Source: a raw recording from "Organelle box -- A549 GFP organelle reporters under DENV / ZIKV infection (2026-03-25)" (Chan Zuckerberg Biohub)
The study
Live A549 human lung adenocarcinoma cells, each well carrying one GFP-tagged organelle marker, were imaged in 3D every 6 hours on a spinning-disk confocal. There were four conditions: two uninfected replicate wells, Dengue virus and Zika virus. The collection allows organelle markers and cell shape to be compared between infected and uninfected cells.

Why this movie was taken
It is one uninfected control field (well B4) of 17 with this marker; no virus was added. Left panel: GFP-tagged SLC3A2, a plasma membrane marker, as a maximum projection that may not span the whole cell depth, shown with gamma 0.7; the brightest parts can saturate. Right panel: label-free phase of the same field, one plane, reconstructed from brightfield. Scale 0.353 µm per pixel. There are only 4 frames, at 0, 6, 12 and 18 h after the first, so cells can move, divide or detach unseen between frames. The machine-predicted nucleus and membrane channels are not shown. Bleaching, drift and focus are uncorrected. Fields of one well may overlap and are not independent replicates.

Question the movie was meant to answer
Without virus, do the number, shape and arrangement of the cells, and the level and distribution of SLC3A2-GFP, change over 18 h, and if so how?

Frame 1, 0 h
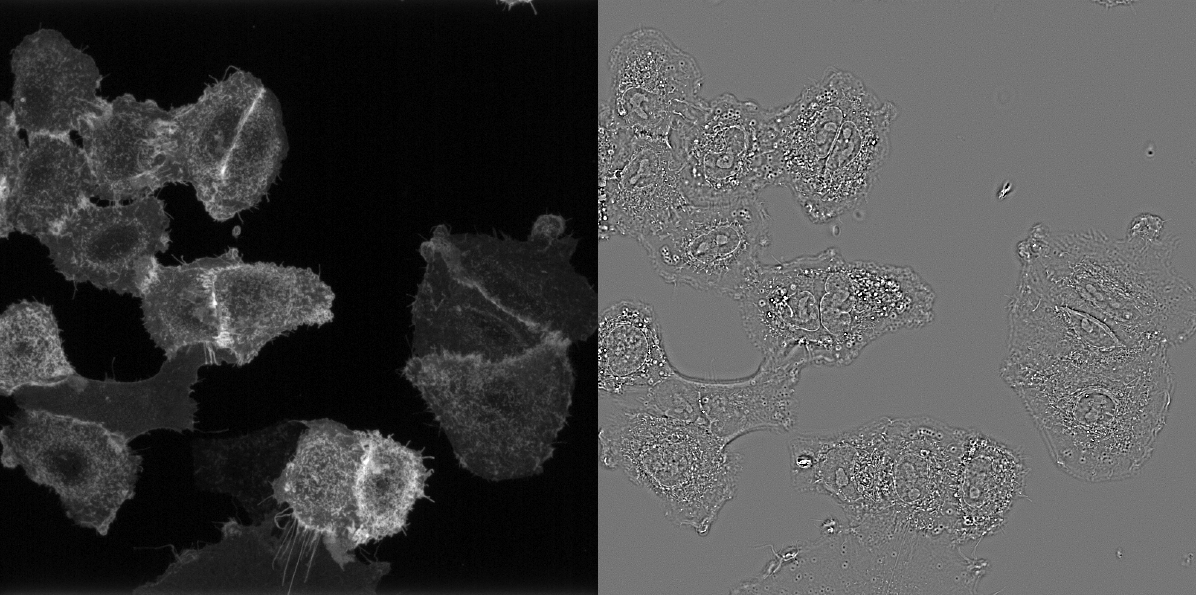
SLC3A2 (CD98hc) is a single-pass glycoprotein that pairs with light chains such as LAT1, carries them to the cell surface and so supports amino acid exchange; it also binds integrin β subunits. Tagged with GFP, it outlines the surface of these A549 cells, an epithelial line that spreads, crawls and divides into loose islands. With no virus added, the series asks how much cell number, shape and surface marker change by themselves over 18 h.

The cells are now subconfluent and well spread, in small islands with bare substrate between them. SLC3A2 covers their surfaces as short strands, probably microvilli and small folds, and extends into fine edge protrusions. It is brightest along several cell–cell contacts, where two membranes seen edge-on could add up without true enrichment. Some straight contacts divide closely matched neighbours, possibly sisters. Long parallel fibres trail from the bright lower pair, suggesting earlier retraction of its edge.

Marker level varies widely: a smooth, stretched cell bridging its neighbours is much dimmer than they are, and one cell beside the bright pair is nearly dark although phase shows it intact. That probably reflects uneven expression. Phase shows nuclei with nucleoli and granular cytoplasm, and no clearly rounded mitotic cell.

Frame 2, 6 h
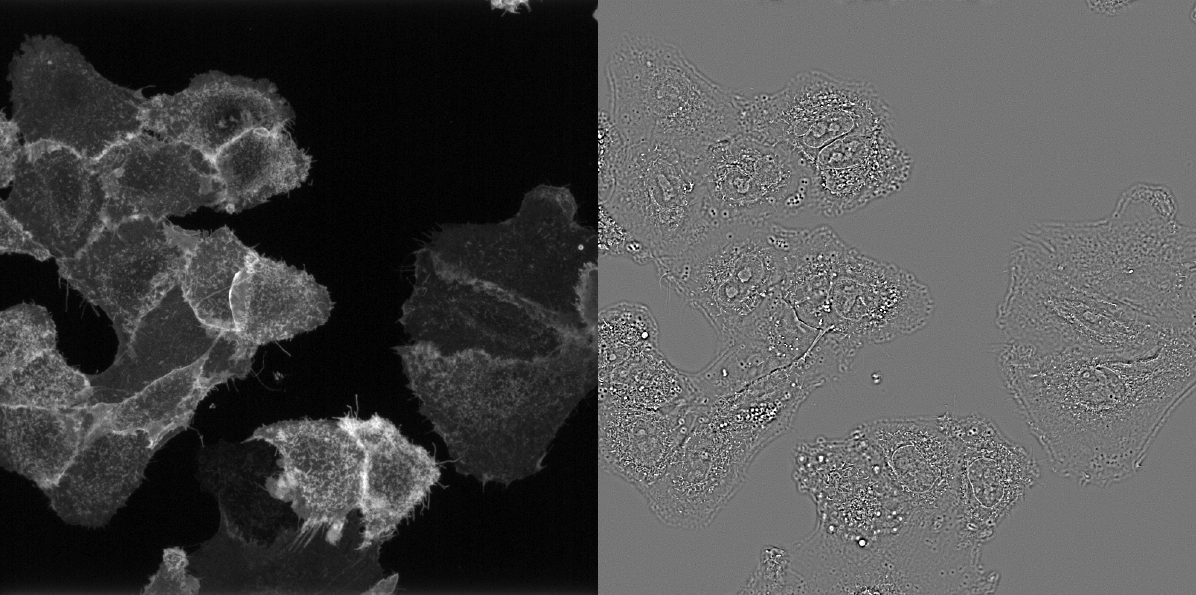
The left-hand island is consolidating: its cells spread and slide together, closing the small gaps between them and building longer continuous contacts, marked by SLC3A2. The dim bridging cell has probably shifted into the cleft beneath the middle cells; if so, its marker per area is now about 1.6 times higher, so not every cell keeps a fixed level. A brighter, elongated neighbour, carrying a cluster of refractile vesicles, lies along its outer side. More cells occupy this lower-left region than before, either by an unseen division or by crawling in; six-hour gaps cannot separate these.

Several flattened upper cells carry more scattered surface strands and are about 15–25% dimmer. Probably spreading draws on membrane stored in microvilli and folds, diluting the marker over more area rather than removing it; in neutrophils, surface wrinkles do unfold during spreading (PMC5575107).

Two likely pairs stay together while remodelling: the uppermost pair's contact has swung round, and the one below now bows into a crescent, suggesting one cell's edge overlaps the other. The bright bottom pair has drawn in most of its long fibres and kept its strong signal. The nearly dark cell beside it, only granular at 0 h, is now studded with round refractile vesicles about 2 µm across, perhaps lipid droplets or vacuoles, so this change needs no virus. The large right-hand cells changed little.

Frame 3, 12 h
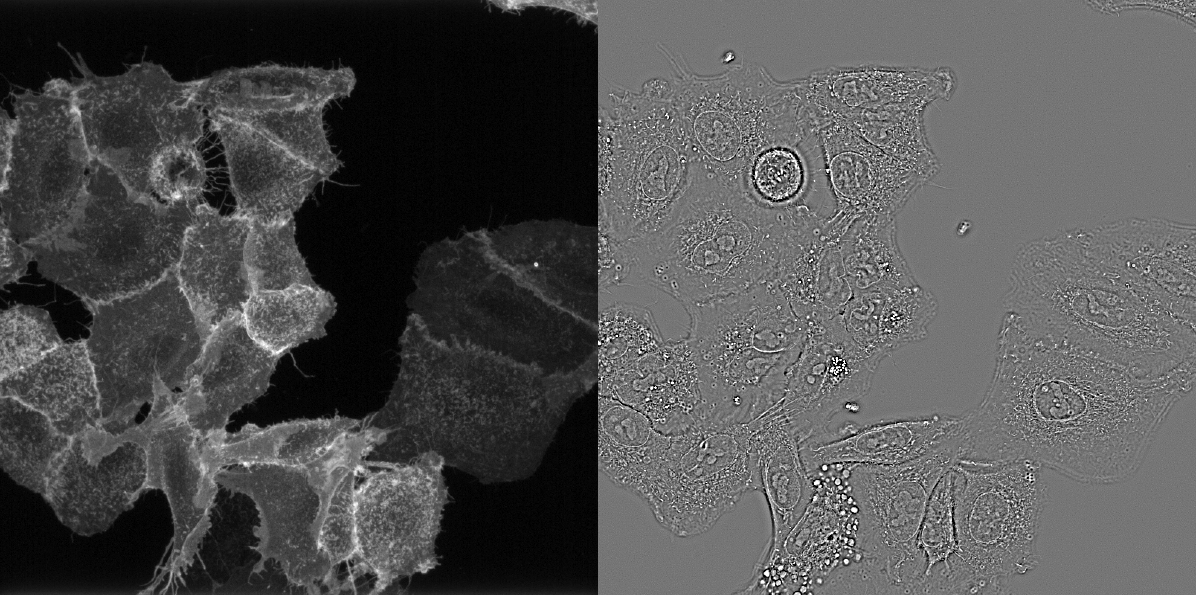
The separate islands are joining into one loose sheet. Elongated cells now bridge the left-hand island to the bottom group, and one reaches the large right-hand cells, its edge fraying into fine SLC3A2-lined protrusions at the meeting point. Broad, flat cells have filled much of the cleft on the left, probably by crawling and spreading into free substrate. One of them has two nuclei, as the dim bridging cell did at 0 h, so it is probably that cell, now broader yet about twice as bright per area; spreading alone does not set marker level.

In the upper island a cell has rounded up: phase shows a refractile sphere about 19 µm across, and SLC3A2 rings it, with fine fibres spanning the gap to its neighbour. Attached fibres fit mitotic rounding, in which cortical tension lifts the cell while retraction fibres keep its footing. Without clearly visible chromosomes early detachment remains possible, since detaching interphase HeLa cells also leave such fibres (PMC10165398).

At the bottom, one cell keeps dense, bright surface strands, but a narrow cell and a smoother, dimmer one now lie beside it. If the latter is its former partner, its marker has fallen; cell exchange could also explain it. What is probably the nearly dark cell still gives very little SLC3A2 signal and now holds roughly twice as many round vesicles as at 6 h, so the accumulation is progressing, possibly as lipid storage or stress without virus.

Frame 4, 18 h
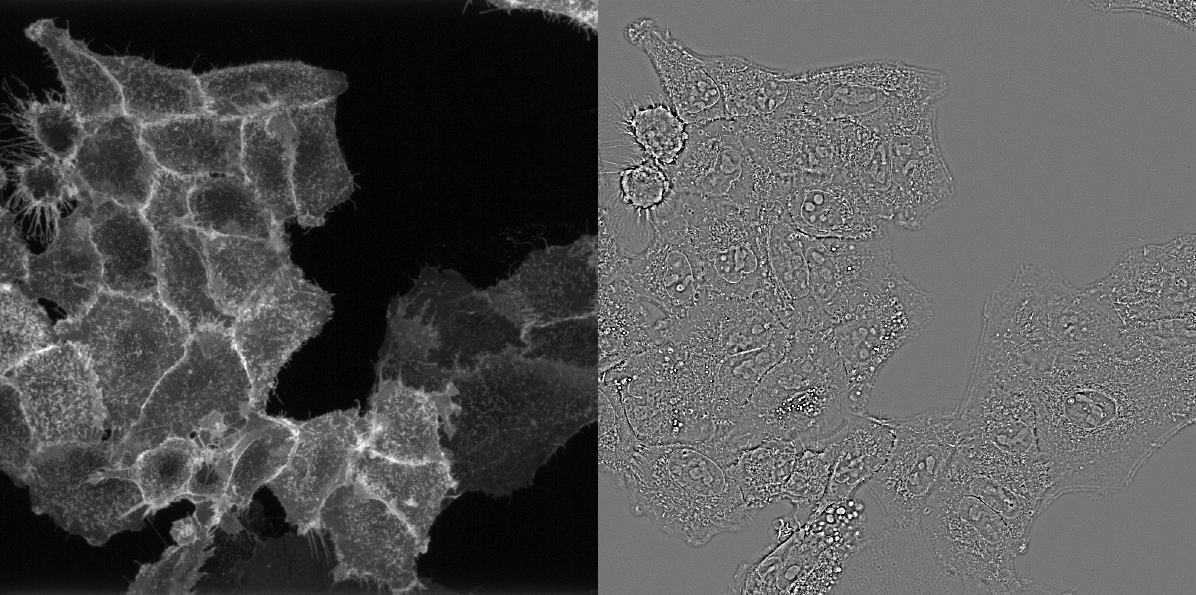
The control cells are multiplying and packing together. The upper island now holds more, smaller polygonal cells with nearly continuous SLC3A2-lined contacts. The sphere seen there at 12 h is gone with its gap closed, which fits completed mitosis and respreading, though its daughters cannot be identified. At that island's left edge, two rounded neighbours, 15–19 µm across and touching at a narrow neck, radiate dense retraction fibres. They are probably sisters finishing division; nearly a day without virus thus includes normal rounding.

At the bottom, a block of at least three cells with SLC3A2-lined contacts and surface strands stands where one bright cell stood. The lower two press their nuclei against a straight shared contact, so they may be its daughters. The block now meets and partly overlaps the edge of the large, dim right-hand cells, closing that gap. Over the field, marker per covered area is about 13% above 12 h. Packing probably contributes, but it is not the whole cause: the broad cell with two nuclei on the left has brightened again without becoming compact, while the large right-hand cell remains dim. Expression or surface delivery probably differs between cells.

The vesicle-filled cell persists, partly covered by a brighter neighbour. The flat cell beside it, present since 0 h, has no such vesicles; it is dim but not as dark as that cell was. In contrast, the vesicle-clustered cell on the left carries ordinary marker, so vesicles do not require low SLC3A2.

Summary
SLC3A2 carries amino acid transporters such as LAT1 to the cell surface. Here its GFP tag outlines A549 cells as they crawl, spread, join and probably divide. At 0 h the cells form separate islands with bare substrate between them, and marker level already differs widely between neighbours. By 6 h the left-hand island closes its small gaps; several upper cells flatten and dim, the bright bottom pair draws in most of its long fibres, and the nearly dark cell beside it fills with refractile vesicles. By 12 h elongated cells bridge the islands, while one cell in the upper island rounds up with fine fibres still attached, which fits mitosis. By 18 h that sphere is gone, the island contains more, smaller polygonal cells with nearly continuous contacts, and two rounded neighbours with dense retraction fibres are probably sisters finishing division. The bottom group now meets the large right-hand cells. The overall direction is from scattered islands toward a packed sheet, although bare substrate remains.

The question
Largely answered for this field. Without virus, cell number rises from about twenty-one to about thirty-six by eye, counting cells cut by the edge (0 versus 18 h). Division probably contributes, but six-hour gaps cannot separate it from crawling in. Cells cover about 50% of the field at 0 h and 67% at 18 h, so mean footprint shrinks from roughly 1,050 to 830 µm². Cells change from spread, irregular forms to compact polygons in the upper island, and islands join (12 and 18 h). SLC3A2 stays at the surface throughout, and its network of contact lines lengthens. Marker does rise: mean signal per covered area climbs at every step, by about 40% in all, and total signal about 1.9-fold, roughly in step with cell number. Two fields of another uninfected well also rise, by about 15% and 22% per area. The rise is not uniform: the large right-hand cell and the flat bottom cell do not gain, which argues against a simple change in illumination. Saturation is negligible, but projection depth and uncorrected bleaching and focus still limit statements about protein amount, and one field cannot represent the well.

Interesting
First, several cells dim as they flatten (0 to 6 h), while the packed field brightens. Membrane stored in microvilli and folds may buffer spreading. However, the dim bridging cell, probably recognisable by its two nuclei, became broader and about three times brighter per area by 18 h, so delivery or expression must also change if it is the same cell. Moderate to low confidence; test with full-depth imaging every few minutes, measuring total marker and area per cell, plus electron microscopy.

Second, the large right-hand cells stay broad and dim while the islands fill in. They could be senescent or simply low expressers; polyploidy is less supported, because the clearest nucleus there, about 18 µm long, is no larger than that of a bright compact cell. Low confidence; test with DNA content, senescence staining, EdU, and antibody to total SLC3A2 alongside GFP.

Third, the nearly dark cell near the bottom changes from granular at 0 h to vesicle-filled at 6 h, with about twice as many vesicles at 12 h; a vesicle-filled cell, probably the same one, persists at 18 h. This could be lipid storage, swollen endosomes or early death. Vesicle-filled cells also occur in another field of this well and in another uninfected well, where some carry clear marker, so such cells alone should not be read as infection or as a result of low SLC3A2. The vesicles are clear; their nature is not. Test with neutral-lipid, lysosome and viability dyes, and count them across conditions.

